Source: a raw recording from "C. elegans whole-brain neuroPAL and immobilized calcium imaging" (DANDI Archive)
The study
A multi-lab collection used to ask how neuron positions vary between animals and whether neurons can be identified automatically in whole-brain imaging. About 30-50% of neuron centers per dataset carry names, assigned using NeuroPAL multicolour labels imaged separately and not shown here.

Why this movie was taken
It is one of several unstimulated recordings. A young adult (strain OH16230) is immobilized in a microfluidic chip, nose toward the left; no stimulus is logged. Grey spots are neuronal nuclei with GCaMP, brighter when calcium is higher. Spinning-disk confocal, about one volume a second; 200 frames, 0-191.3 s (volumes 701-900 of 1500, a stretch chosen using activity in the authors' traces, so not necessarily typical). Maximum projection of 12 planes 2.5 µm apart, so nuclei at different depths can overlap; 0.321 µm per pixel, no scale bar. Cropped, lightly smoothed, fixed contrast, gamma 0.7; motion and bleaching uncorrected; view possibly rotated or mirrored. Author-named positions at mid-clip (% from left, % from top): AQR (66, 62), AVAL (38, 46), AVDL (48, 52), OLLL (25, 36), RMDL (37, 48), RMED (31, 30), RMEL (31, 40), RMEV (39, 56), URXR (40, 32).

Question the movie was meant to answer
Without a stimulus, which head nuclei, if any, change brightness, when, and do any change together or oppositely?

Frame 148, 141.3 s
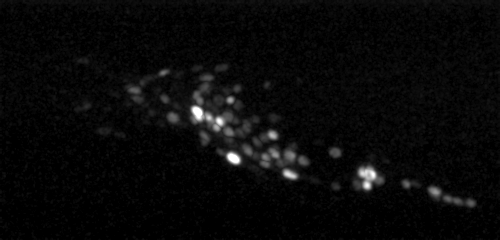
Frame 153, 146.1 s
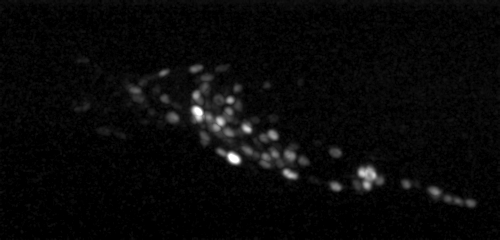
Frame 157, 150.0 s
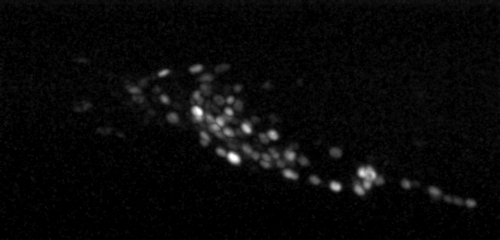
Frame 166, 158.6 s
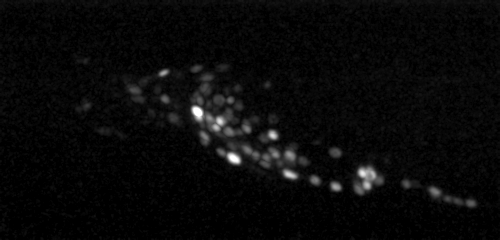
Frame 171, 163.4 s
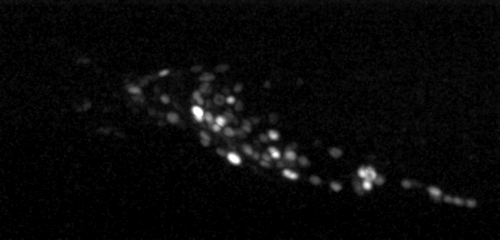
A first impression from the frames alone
An exit from the high-AVA state is aborted midway, and early members of the opposing group turn down before AVA rebounds. Frames: the opposing group returns from about 144 s and the likely AVAL's unsaturated rim loses well over half its rise. The AVDL-assigned nucleus and its anterodorsal neighbour weaken by 150-152 s, while AVAL turns up only at about 155.7 s and saturates by 157.7 s. At 157.7-158.6 s both chain nuclei are still clearly bright beside a saturated AVAL, so late followers report a bid that early members have already abandoned. Established: AVA and RME activities are usually opposed. Inference: sustained opposing activity may be needed to finish an exit, and a short early pulse may pass down the sequence after its source has stopped. This rests on one event, AVAL may overlap RMDL, and calcium kinetics could distort the order.

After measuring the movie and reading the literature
Brief exits from worm reversal-like state fail early
In one brief, failed interruption of the reversal-like brain state in each of four immobilized worms, a few opposing (forward-like) neurons begin to fade one to five seconds before most reversal neurons brighten again, but those cells fade first by a similar or longer margin in ordinary switches too, so this looks like the normal switch happening early and not a special 'abort' mechanism.

What could not be tested comes first: there was no perturbation, no single-plane data and only 200 of 1500 volumes per animal, so cause and cell identity stay open. The one test that could separate an abort mechanism from an ordinary switch came out against the abort mechanism.

An immobilized worm's brain alternates between a reversal-like state, marked by AVA, and a forward-like state, marked by RME and its partners. The reader noticed one failed switch, and the pixels show it. AVA's unsaturated rim and a co-active unsaturated cell fall from about 141-143 s, bottom at 152-155 s and recover by 158 s. The anterodorsal cell turns down at 149.0 s and the AVDL-assigned nucleus near 151 s; chain cells follow at 152.5-153.8 s, and RME turns with AVA at 154-155 s. The early falls exceed those cells' plateau fluctuations. One correction: the chain cells are still bright at 158 s because calcium clears slowly.

Each of three other animals has one such event. Across the four, 35 of 40 automatically selected opposing cells turn before the AVA group's median, but only 15 of 40 before its earliest member, and none of 13 in rec_16013642. Estimating drive with each cell's own calcium decay keeps 16 of 18 chosen cells ahead, 8 of them by more than one frame; the two named early cells lead by about 3 s. A cruder deconvolution had pointed the other way.

In three animals, matching cells hold a plateau for at least 20 s after completed exits but decay within several seconds in aborted ones. Yet before full AVA-state entries the same cells lead as well, in 21 of 22 cell-events, and the two early cells in the main movie lead by nearly the same time: 4.1 against 3.4 s, and 2.7 against 2.5 s. An aborted exit is best read as a very short forward-like episode ended by the usual route. One feature does not fit: in the main animal, four of six cells tie with AVA in the abort although they lead it in the full entry. They may have been caught while still being recruited (inference, one animal).

Projection could misname a nucleus or shift one cell's turn, but is unlikely to give the same group order in four animals. AVD is classically a reversal neuron, so the AVA-opposed nucleus at its mark may be another cell.

The record is silent and the source paper could not be opened. Interrupted reversals and mutually connected command units are known (PMC4798983); activity foretells command switches (PMC6624016). What is left as new is the group order inside aborted exits, seen in four events: repeatable and modest.

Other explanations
(a) Sustained early activity is needed to complete an exit, and a pulse travels down a sequence after its source has stopped (the reader's inference), about 13%. For: early cells drop before late ones in main, surviving deconvolution; order correlation in 2 of 4 movies. Against: no significant order in the other 2; 21/22 cell-events also lead in full entries; no perturbation.
(b) Calcium kinetics create the lag, about 5% as a full account. For: AVA-group decay constants (about 10-20 s) exceed those of the early cells (about 3-8 s in most); a first deconvolution with one common constant put the AVA drive minimum at or before the opposing half-off, which goes against a lead. Against: that test compared unmatched criteria; the matched one keeps the lead in all four movies, though mostly near or under one frame outside the earliest cells.
(c) A common unseen input quenches the forward group and restarts AVA, about 5% as a separate account; compatible with the best explanation and not testable here.
(d) Imaging artefact, about 2%. Motion and saturation are excluded as above. The maximum projection can mix nuclei at different depths and could distort one cell's turn time or name, but is unlikely to produce the same group order in four animals.

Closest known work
Nearest opened: PMC4798983 (Roberts 2016, passages). Same: reverse-pause-reverse events in moving worms, and reciprocally connected stochastic command units. Differs: behaviour as proxy for command state; no cell-by-cell calcium. Left as new: only the group order (35/40 cells before the AVA median) within 4 aborted exits, plus the finding that full entries share it.
PMC8570696 (Sordillo & Bargmann 2021, passages): AVA/RIM/AIB against AVB/RIB/AIY; RIM lengthens both reversals and forward runs; cites 'thwarted reversals' with pauses when AVA is impaired. Differs: no order of cells in aborted exits.
PMC6624016 (Brennan & Proekt 2019, passages): immobilized whole-brain data; activity predicts motor-command timing up to 30 s ahead, so early change before AVA onset is expected. Differs: no aborts in the passages read.
PMC7338056 (Wang 2020, passages): feedforward excitation and mutual inhibition govern reversal exit; RIB rises at exit. Differs: evoked escapes, completed exits.
PMC5120884 (Lim 2016, passages): RID sustains forward runs; ablation shortens them. Differs in cell and method.
PMC13661047 (passages): AVA and RME clusters; no timing of aborts found.
Kato 2015 (recalled, not opened): a lead only.

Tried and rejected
AVAL core for timing (saturated in 83 frames; rim and unsaturated V3 used). Labels taken literally (they sit about 6 px left of and 3 px above nuclei). 'First on, first off' as a rule (fails in 2 of 4). 'Early fall is specific to aborts' (fails in full entries). Late chain brightness as ongoing drive after 155 s (fits passive decay). Common-constant deconvolution (went against the lead, unmatched criteria; replaced by). Hinge fits for full entries (broad and biased early by slow decline; threshold crossings used instead). Limits: cells in other movies were chosen after looking, with a check as the automatic check; the automatic AVA list includes some slowly drifting cells; the AVA group in rec_16013642 is assigned by behaviour only.

